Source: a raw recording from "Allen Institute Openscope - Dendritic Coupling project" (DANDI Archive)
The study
Awake head-fixed mice, free to run on a wheel, are habituated to Gabor-patch sequences and natural movies whose patterns are violated in later sessions. A dual-beam two-photon mesoscope images two depths of a visual cortical area at once, to study coupling between apical dendrites and cell bodies.

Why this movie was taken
It is one of many recordings, not chosen for what it shows, and may be uneventful. Female mouse 621603 (Rbp4-Cre;Camk2a-tTA;Ai93, 174 days), lateromedial visual area; GCaMP6f in layer 5 pyramidal neurons, brighter when calcium rises. Left panel: nominal 30 um, aimed at apical dendrites; right: nominal 352 um, aimed at cell bodies. A bright cell can ghost at the same spot in the other panel. Clip 0 to 44.41 s, 160 frames (about 0.28 s each), 3 raw frames averaged from 10.7 Hz; motion-corrected and denoised by the authors; contrast fixed, set separately per panel, gamma 0.7. Scale not recorded. Gabor sequences throughout (four 0.3 s images, then 0.3 s blank, every 1.5 s); pattern-violating sequences 7.8-13.5 s and 31.8-37.5 s. Running speed 0 cm/s throughout.

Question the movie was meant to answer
Does activity in either plane change over time, with the Gabor sequences or their violations, and is it related between the two depths?

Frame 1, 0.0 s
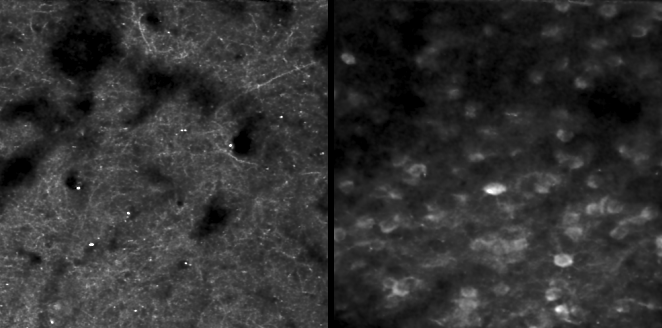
Layer 5 pyramidal neurons of the lateromedial visual area are sampled here at two levels. Their cell bodies receive mostly local and feedforward input, while their apical dendrites climb to layer 1, where feedback from other areas arrives. In other work, spikes propagate back into these dendrites, and strong tuft input can trigger dendritic calcium spikes that promote bursts. The recording asks whether expected and violated Gabor sequences change calcium at either level, and whether the two change together.

In the superficial plane, fine labelled processes form a dense mesh with a few longer dendrite-like branches, interrupted by unlabelled blood vessels. The scattered bright puncta could be active varicosities or merely stable deposits, so they need to be followed over time. In the deep plane, many somata appear as rings because GCaMP6f is largely excluded from the nucleus, amid a haze of out-of-focus neuropil. The dimmer upper-left region there probably lies in the shadow of the large vessels above.

The mouse is stationary and no violation has occurred. Most somata are dim, consistent with sparse firing, but one central soma is strikingly bright. It may be spiking, or it may hold excess indicator; a single frame cannot distinguish these.

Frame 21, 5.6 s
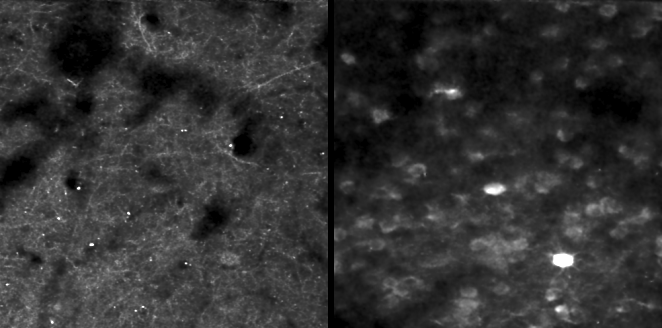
Individual layer 5 neurons fire in brief episodes, some alone and one small group together, all before any violation. The central soma flares near 1.7 s and again at 4.7 s, and by 5.6 s it is at least halfway back, as expected for GCaMP6f after a short burst. This answers the opening question: it spikes on top of a persistently bright baseline. At 3.6 s a soma with an oblique process below and left of it, a right-edge soma, a top-right soma and one beside a hooked ring-shaped cell brighten together, so they may share input. Counted in 1.5 s steps back from the block onset at 7.8 s, a sequence began at 3.3 s, so its first Gabor image could be that input.

The lower-right soma, a steady ring until 4.7 s, is now saturated with short proximal dendrites visible, so it has probably just burst. Two somata in the dimmer upper-left region also light up, so cells there are dim but responsive.

In the superficial plane, a short V-shaped dendritic segment brightens at a branch point. No active soma lies at the matching deep position, so this is probably real dendritic calcium, from a back-propagating spike or local input. The faint rounded patch farther down matches the saturated soma's position and is probably its ghost. Several of the brightest puncta stay constant, favouring stable deposits, but two others on the left rise from about 5.0 to 5.3 s, just as the upper-left pair starts firing, and are not ghosts of it.

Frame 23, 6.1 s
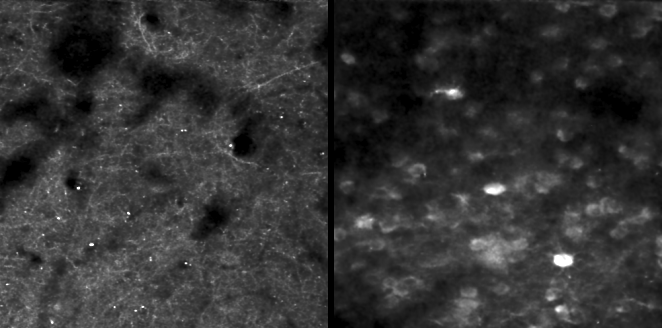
Several layer 5 neurons are clearing calcium from their recent bursts while another begins to fire, so activity passes from cell to cell with no population response, still before any violation. The leftmost of the two active upper-left somata fades stepwise to a faint outline within about half a second, a decay expected for GCaMP6f once spiking stops. Its neighbour peaks at 5.9 s and stays bright along with its attached process, so it has probably kept firing. The lower-right soma dims and loses its halo, and its superficial ghost vanishes with it, which supports the ghost reading. A soma at the left edge, lower down, brightens only at 6.1 s, and a blurred patch near the bottom centre rises from 5.9 s, probably from cells or neuropil just out of focus.

In the superficial plane, the V-shaped dendritic segment peaks at 5.9 s and collapses by 6.1 s, so its signal was a transient rather than stable label. It peaks a frame after the fading upper-left soma and clears much faster than the persistent one, so timing does not identify its parent. The two puncta that rose with the upper-left activity stay bright alongside the persistent soma.

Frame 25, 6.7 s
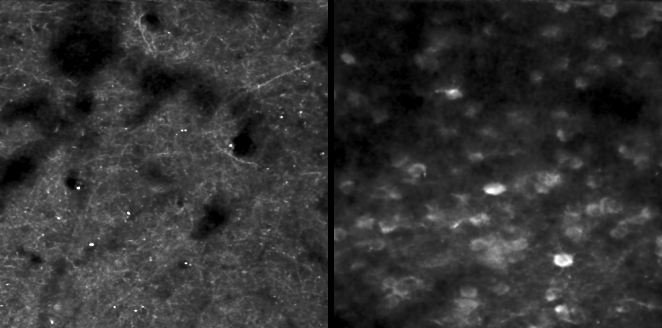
A layer 5 cell that fired at 3.6 s fires again while the other bursts end, still before any violation. Below and left of the central soma, the same soma and short oblique process brighten together step by step from 6.1 to 6.7 s. The process is probably that cell's proximal dendrite filling with calcium as it spikes, though it could belong to a neighbour. If sequences start every 1.5 s in step with the block onset, they began at 3.3 and 6.3 s, so both rises peak within about 0.4 s of a start and could be responses to the first Gabor image; two cycles cannot establish that. Part of the cell cluster to the right of the central soma also rises, but the right-edge and top-right cells that joined at 3.6 s stay quiet, so membership is not fixed.

The left-edge soma drops sharply by 6.4 s, so its episode was brief, probably only a few spikes. The lower-right soma is a ring again as its calcium clears, and the upper-left soma and its process dim together, so its prolonged firing is probably ending. The diffuse patch near the bottom centre recedes slightly.

The superficial plane shows no clear dendritic transient matching the newly active cells; their tufts may lie outside the field or remain quiet.

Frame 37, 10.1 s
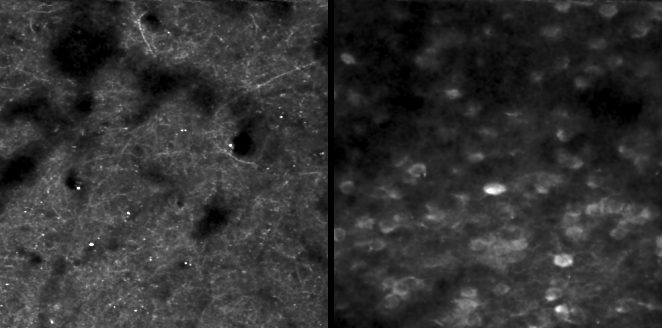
The active layer 5 neurons fall quiet over this interval, and the first two seconds or so of the violation sequences recruit no visible population response. Most of the decline precedes the 7.8 s onset, so the violation cannot have caused it. The soma and oblique process below and left of the central soma lose their signal together by 7.3 s, which supports one cell and its dendrite, and the cluster to the right of the central soma fades too. The upper-left soma dims in steps until about 8.9 s, slower than GCaMP6f clearance after a single spike, so its firing probably tapered off.

The one clear new event is small: a thin neurite above and right of the central soma brightens at 8.9 s, peaks near 9.2 s and then weakens, with no soma visibly joining it. It flared almost as strongly near 3.1 s, before any violation, so it need not be a violation response.

In the superficial plane, a single punctum near the top flares at 8.9 to 9.2 s, in step with the neurite, and a branch beside the top vessel brightens slightly. One coincidence cannot link the depths. The two puncta that rose with the upper-left soma dim slowly as it does, which is the more suggestive pairing.

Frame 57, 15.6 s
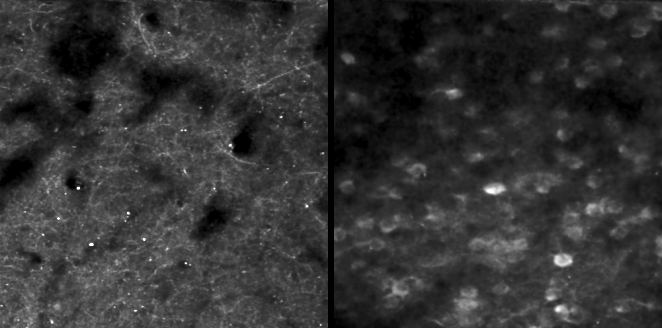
Layer 5 neurons keep firing one or two at a time through the rest of the violation block and after it, still with no population response. The thin neurite flares again at 10.9 and 12.3 s. With the 9.2 s flare, that makes three about 1.5 s apart, so it may follow the sequence rhythm, although it also flared before the block. The blurred bottom-centre patch rises near 11.2 s, and a soma in the cluster above the lower-right cell brightens at 11.7 s. The lower-right soma then saturates at 12.6 s along with the process rising from it, and is a ring again by 13.7 s, as expected after a short burst. Since it burst similarly before any violation, each time 0.2 to 0.3 s after a sequence start, this need not be a violation response.

A soma in the lower-left group rises at 13.7 s. The upper-left soma recovers from 14.0 s, just after the block, and it and its attached process brighten further by 15.6 s, probably from renewed spiking.

In the superficial plane, the same two left-hand puncta that rose near 5.3 s rise again at 14.0 s, within a frame of the upper-left soma. This repeat is the first real sign of a link between depths: they may be spines or short dendritic stretches of that cell, or boutons of a cell sharing its input. The V-shaped segment stays dark, so it probably belongs to another cell. Other isolated puncta appear by 15.6 s.

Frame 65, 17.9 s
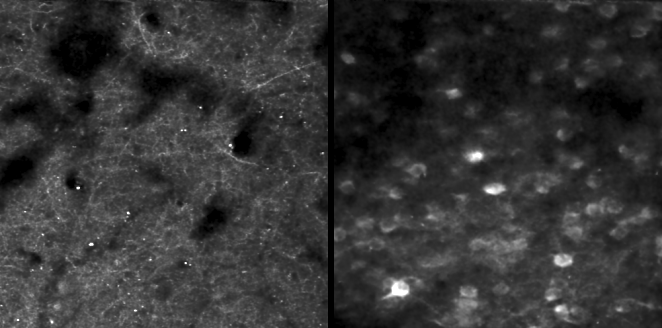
Layer 5 firing passes to two new neurons during expected sequences, about four seconds after the violation block ended. The upper-left soma and its process peak at 16.2 s, then fade, the process almost completely, so that renewed spiking was brief. The soma just above and left of the central one lights up at 17.6 s and is brighter still at 17.9 s, so it is probably still spiking.

A lower-left soma, a dim ring until 17.6 s, saturates by the next frame together with its short proximal dendrites. Such a steep rise probably reflects a high-frequency burst, with calcium entering soma and dendrites together. Neighbouring somata stay near baseline, so this is not a shared population response.

In the superficial plane, a faint rounded patch at the bursting soma's position is probably its ghost. Several puncta seen at 15.6 s have faded, so they were transient. The two left-hand puncta dim gradually, again in step with the upper-left soma, which strengthens that pairing, but no longer dendrite brightens with any of these cells.

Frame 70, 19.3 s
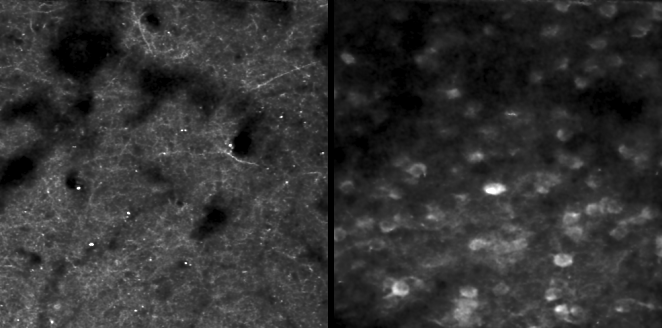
A superficial dendrite becomes active just after several brief deep bursts, during expected sequences. Beside the vessel right of centre in the superficial plane, a dendritic branch is unchanged through 19.0 s and brightens abruptly at 19.3 s, and a thin, beaded process running leftward from it stands out in the same frame. Its long, fine shape has no bright counterpart at that position in the deep plane, so this is probably real dendritic calcium, from local input or spikes propagating back from an unidentified soma.

In the deep plane, the soma above and left of the central one dims from 17.9 s, so its burst was short. The lower-left soma peaks at 18.2 s, then clears back toward a ring, and its superficial ghost goes with it. The hooked ring-shaped cell brightens for two frames at 18.2 to 18.4 s. A second soma near the lower-right bottom edge bursts at 18.4 s and is fading by 19.0 s. The thin neurite flares again, peaking near 19.0 s, without a violation. All these peak before the dendrite brightens; only the central soma's modest rise at 19.0 to 19.3 s overlaps it, and one coincidence cannot establish coupling.

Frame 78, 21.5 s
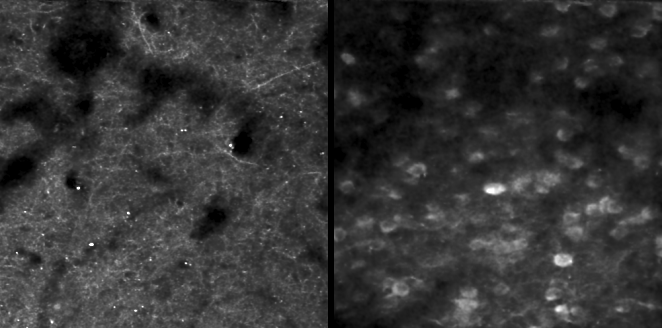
The superficial dendritic event ends, and layer 5 firing shifts to other deep cells, still during expected sequences. The branch beside the vessel is brightest at about 19.6 s, and both it and its leftward process fall sharply by 20.1 s, so their calcium signal was a shared transient rather than stable label. The deep thin neurite has already faded at 19.6 s, and the central soma is dimming by then, which weakens the suggestion that either is linked to this dendrite.

In the deep plane, a small patch below the central soma flashes at 19.8 s and a soma below and left of the hooked ring-shaped cell follows at 20.1 s; each is much dimmer a frame later, so both were probably brief spiking episodes. The lower-left burster keeps clearing to a ring. From 21.2 s the cluster to the right of the central soma rises as a diffuse patch, probably several cells plus out-of-focus neuropil, and the lower-right soma brightens by 21.5 s. No superficial dendrite rises with them, so these events add no evidence of coupling.

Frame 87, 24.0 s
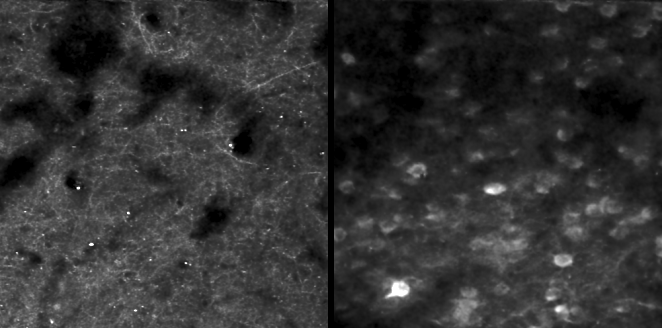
The layer 5 plane mostly quietens until one neuron bursts strongly at the end of the interval, again during expected sequences. The lower-left soma is an unchanged ring through 23.5 s. By 24.0 s it saturates, filling its previously dark nuclear region in the image along with a short proximal dendrite. This is probably the same cell that burst near 17.9 s, so it can fire intensely more than once without a violation. Its neighbours do not join, which argues against a shared drive strong enough to recruit the local group.

The cluster to the right of the central soma loses its diffuse signal, mostly by 22.3 s, and two somata in the upper-left region fade over a similar period, so their activity was ending. The lower-right soma clears more slowly. A top-right soma brightens briefly near 22.9 s, probably from a few spikes.

Superficial dendrites show no new transient, including when the burst begins. That does not exclude coupling, because this cell's tuft may lie outside the field.

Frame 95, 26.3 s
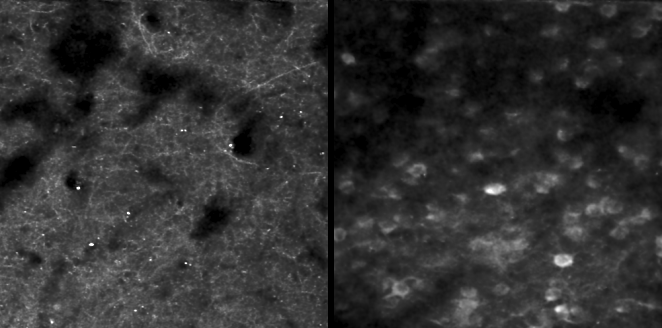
Layer 5 activity passes through a quick series of brief bursts and then subsides, still during expected sequences. The lower-left soma clears rapidly, from saturated at 24.0 s to a dim ring by 24.9 s, so its burst was intense but short. As it declines at 24.3 s, a small soma below the central one and a blurred patch near the bottom centre flash together; both are back near baseline by 24.9 s, probably after a few spikes each. That overlap could be chance or shared input.

The lower-right soma, a stable ring through 24.3 s, saturates at 24.6 s and fades over the next second or so. This is its third strong burst, after 5.0 and 12.6 s, and all three begin 0.2 to 0.3 s after a sequence start, counting in 1.5 s steps from the block onset. The first image of a sequence therefore probably helps drive it, on a minority of cycles, and its burst during the violation block looks even less specific to violations. No new burst follows, and the central soma stays steadily bright.

Superficial dendrites show no matching transient, so these somatic bursts again provide no evidence of coupling.

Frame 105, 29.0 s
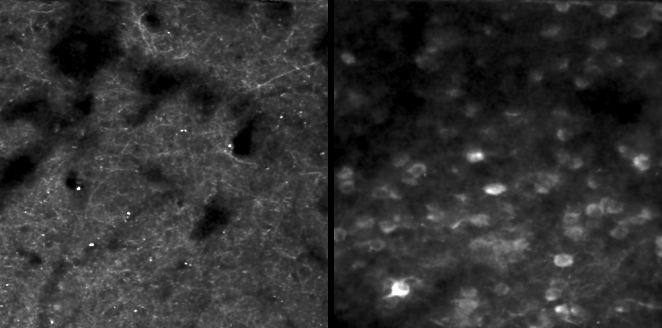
Layer 5 activity passes from one cell firing twice to several cells firing together, still during expected sequences. The soma above and left of the central one brightens by 27.1 s, dims by 27.7 s, then saturates at 28.2 to 28.5 s before falling again, so it probably fired two bursts, the second stronger. Their spacing of just over a second is shorter than the 1.5 s sequence period, so they need not follow the same image.

The lower-left soma, a ring at 28.5 s, saturates by 28.8 s with its short dendrites in what is probably its third burst. At 29.0 s a soma near the right edge, one at the left edge, and the oblique process with its adjoining soma rise together. The right-edge cell and the oblique pair also fired together at 3.6 s, both times within about 0.3 s of a sequence start, so shared visual input is more likely than chance. Most other cells stay unchanged, and the next violation is almost three seconds away.

In the superficial plane, the second burst leaves a faint rounded ghost at its position. One short segment near the left edge brightens weakly at 28.2 to 28.5 s, too small a change to assign to a cell.

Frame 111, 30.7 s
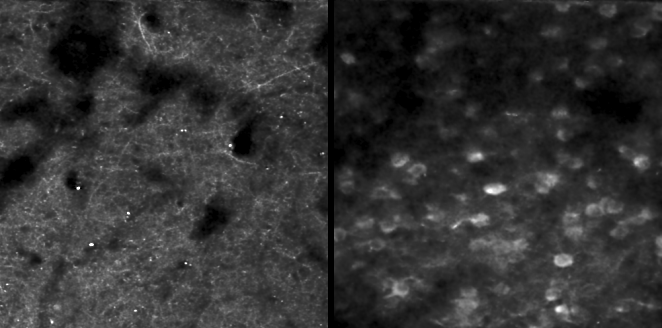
Some of the layer 5 cells that rose together at 29.0 s fire together again, still before the second violation block, so this is a recurring group. The right-edge soma and the oblique process with its adjoining soma dim by 29.6 s, then rise again from 30.4 to 30.7 s, the process and its soma more strongly than before. The oblique pair has now fired strongly at 3.6, 6.7, 29.0 and 30.7 s. If sequences start every 1.5 s in step with the block onsets, each peak falls 0.2 to 0.4 s after a start, so the first Gabor image of an expected sequence probably drives it. It skips most cycles; in other work with this design each sequence takes a random mean orientation (PMC10192216), so orientation preference could explain the skipping.

Membership changes, however. The lower-left soma clears to a ring by 29.9 s and stays there, and the left-edge soma does not return. The soma beside the hooked cell, which also fired at 3.6 s, and the cluster to the right of the central soma join instead, while the thin neurite flashes at 30.2 s and weakens.

In the superficial plane, a few upper branches look slightly sharper at 30.7 s, too small a change to separate from a focus shift, and no dendrite clearly joins this group.

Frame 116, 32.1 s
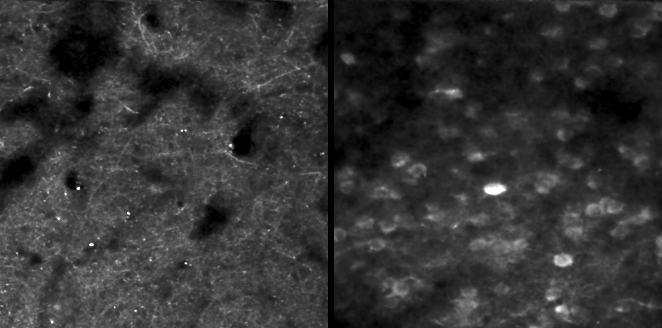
The central layer 5 neuron fires another burst, but it starts just before the violation block. Its soma brightens by 31.6 s, saturates at 31.8 s and starts clearing by 32.1 s, so the 31.8 s onset cannot have caused the initial rise. Its flares near 1.7 and 4.7 s also began in the last few tenths of a second of a sequence, so it probably responds to the fourth image or the blank. A faint superficial patch at its position is probably its ghost.

Part of the recurring group fires again as the first violation sequence begins. The soma beside the hooked cell returns at 31.8 to 32.1 s as strongly as at 30.7 s. The oblique process and its soma, which had dropped within one frame, rise weakly at 32.1 s, again about 0.3 s after a start, while the right-edge soma stays dim.

The upper-left soma and its process brighten at 32.1 s. The two left-hand superficial puncta rise with it, about a frame ahead, for a third time. In the same frame, short superficial dendritic segments appear, the clearest below and right of the soma's matching position. Their different place and shape argue against a ghost, but none of them lit when this soma fired near 5.9 and 16.2 s, so they may belong to another cell.

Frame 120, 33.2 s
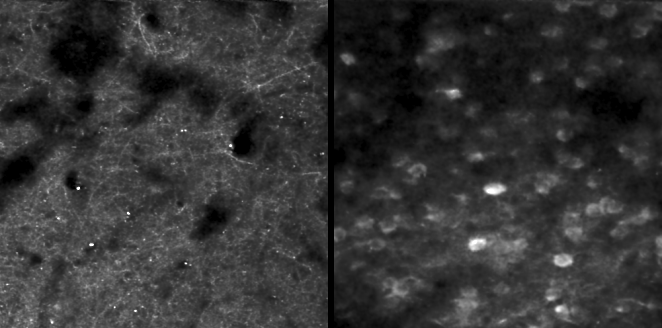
Superficial dendritic segments fire together early in the violation block while the upper-left layer 5 neuron is active, but they are probably not its dendrites. The soma and its process brighten further by 32.4 s, when the segments also peak. By 33.0 to 33.2 s the soma has lost part of its signal while the segments are almost gone. At least five separated segments change in step, so they are probably branches of one tuft; in V1, sibling branches of one tuft nearly always fire together (PMC6974354). This soma fired as strongly near 5.9 and 16.2 s without lighting any of them. Attenuation on the way up could explain that, since that study saw many somatic events fail to reach the tuft, but a different parent is simpler. A blurred patch higher in the upper-left deep plane rises with the segments and could be that parent, out of focus. The two left-hand puncta have followed the soma through all three episodes, so they are the better link between depths, by shared membrane or shared input.

The central soma clears slowly, while the soma beside the hooked cell and the oblique process's tip fade by 32.4 s. At 33.2 s a soma below the central one abruptly bursts without its immediate neighbours or any new superficial transient, so there is still no population response.

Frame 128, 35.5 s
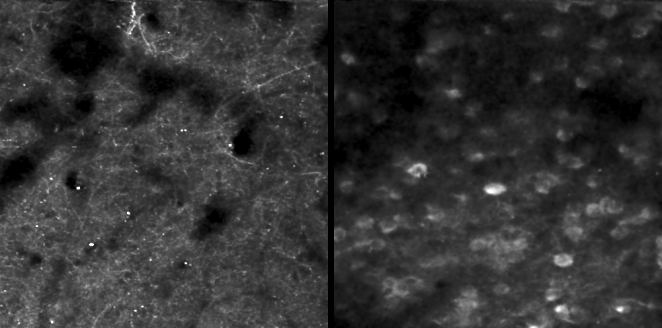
Superficial dendrites become more active midway through the violation block, but out of step with the upper-left layer 5 neuron. Two separate segments at the right edge of the superficial plane light up together at 34.1 s, stay bright at 34.4 s and fade by 34.6 s, perhaps as branches of one tuft. A cell cut by the bottom edge of the deep plane flashes at 33.8 to 34.1 s and could share their input or be their parent. At 34.9 s a long dendrite at the lower left and a branch beside the top vessel peak together. By 35.5 s the lower-left dendrite has faded while a second segment beside the vessel is intense and knobbly, probably because calcium fills both shaft and spines, as in a dendritic spike or strong back-propagation. At least two groups of dendrites therefore fire within a second. The upper-left soma keeps dimming meanwhile, so it is an unlikely source.

In the deep plane, the soma below the central one is still saturated at 33.5 s but close to baseline by 34.1 s, a brief burst. The hooked cell and a soma near the lower-right corner brighten at 35.5 s. Either could share the knobbly segment's activity, but one coincidence with two candidates cannot assign a parent or show a violation response.

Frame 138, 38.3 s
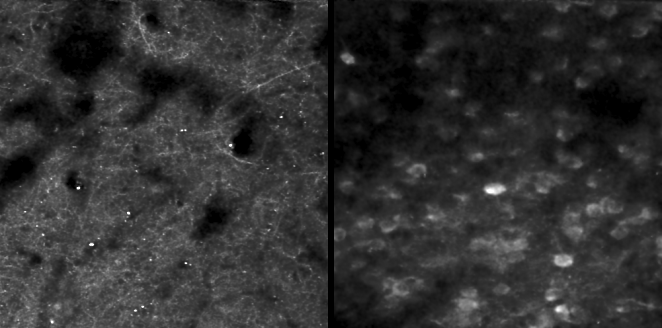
The superficial dendritic event ends quickly, and layer 5 firing passes to two other cells late in the violation block. The knobbly segment loses almost all its signal by 36.0 s, so the spine-like detail reflected a calcium transient, not stable label. The hooked cell and the soma near the lower-right corner also drop by 36.0 s. The hooked cell then brightens again at 36.9 s, as it did near 18.4 s, with the segment silent both times, so it is the weaker candidate parent. The lower-right-corner soma fires only with the segment and matches it frame for frame, although a single shared event is still thin evidence.

A soma at the bottom edge flares at 36.3 s and is near baseline by 36.9 s, a brief burst. By 36.9 s a soma at the far upper-left edge saturates along with a short process, probably its proximal dendrite. It then clears gradually through 38.3 s, past the block's end at 37.5 s, while the other upper-left soma keeps dimming. Neither burst has a clear superficial counterpart.

The return to expected sequences brings no population change. By 38.3 s the thin neurite faintly reappears, and the repeatedly active lower-right soma is modestly brighter.

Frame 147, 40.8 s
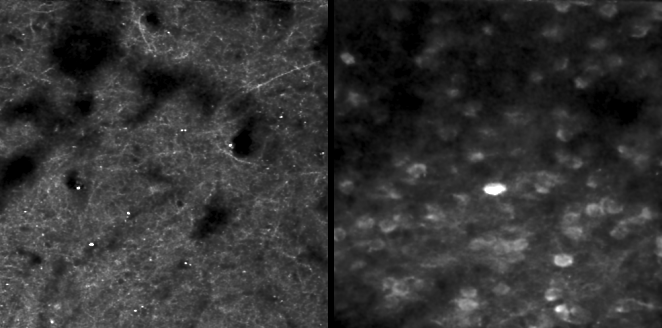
Layer 5 firing moves through several neurons one after another during expected sequences, with no population response. The soma at the bottom centre brightens at 39.7 s, saturates at 39.9 s and is nearly back to baseline by 40.8 s, so it probably fired a short burst. The blurred patch seen there earlier may have included this cell. The soma above and left of the central one rises at 39.9 s and stays up at 40.2 s, while a soma at the upper-left edge appears only at 40.2 s; both are fading by 40.8 s. These staggered starts argue against one tightly synchronous drive, although differing response latencies could contribute.

The central soma then saturates between 40.2 and 40.8 s. Its bursts near 4.7 and 31.6 s also began outside the violation blocks, so its firing needs no violation.

In the superficial plane, a faint rounded patch at its position is probably its ghost. No dendrite clearly brightens with any of these cells, so nothing here strengthens the earlier candidate for coupling.

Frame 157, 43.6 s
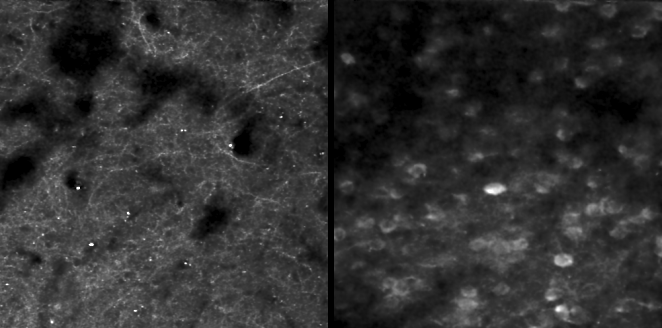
A superficial dendrite fires while the layer 5 plane shows only a few brief events, during expected sequences. The central soma clears by 41.3 s, saturates again at 42.2 s and then declines, so it probably fired a second burst. Like its flares at 1.7, 4.7 and 31.6 s, the bursts of 40.5 and 42.2 s begin in the last few tenths of a second of a sequence. Five or so strong rises at one phase make chance unlikely, so the fourth image or the blank probably drives it on some cycles.

The soma near the upper-left edge, almost at baseline at 41.3 s, flares at 41.6 to 41.9 s and fades by 42.7 s. A diffuse patch higher in that region, probably a cell slightly out of focus, brightens only at 42.2 s and is gone by 42.7 s. These staggered peaks argue against one synchronous drive.

In the superficial plane, the long straight dendrite toward the right brightens at 41.6 s, peaks at 41.9 s and is back by 42.5 s, together with a separate segment at the right end of the top edge. They may be branches of one tuft. The upper-left-edge soma is active in the same frames, but its earlier rise at 40.2 s left this dendrite unchanged, so the pairing is weak. By 43.6 s the superficial plane is quiet.

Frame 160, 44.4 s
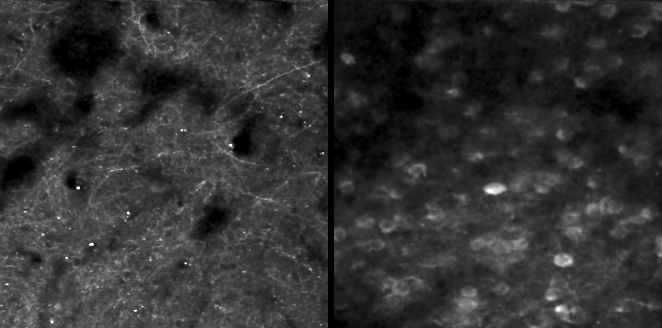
Superficial dendrites have a brief calcium event just as the clip ends, during expected sequences, while the layer 5 somata stay nearly quiet. At 44.1 s, three separate segments brighten together across the middle of the superficial plane: one right of the left-hand vessels, one just above the lower central vessel, and one farther right. By 44.4 s they have lost most of that signal. Nearby processes change much less, so a focus shift is unlikely. The segments may be branches of one tuft invaded by spikes, or tufts sharing input. The lower-right soma and its process rise only slightly at 44.1 s, too little to name a parent.

Over the whole clip, both planes show sparse, brief activity with no visible population response to sequences or violations. Individual deep cells do follow the sequences: the oblique cell and the lower-right soma fire just after a start and the central soma just before one, each on a minority of cycles, inside or outside violation blocks. The best link between depths is the pair of left-hand superficial puncta that rose and faded with the upper-left soma near 5.9, 16.2 and 32.4 s. Testing it needs repeated trials and faster, simultaneous imaging.

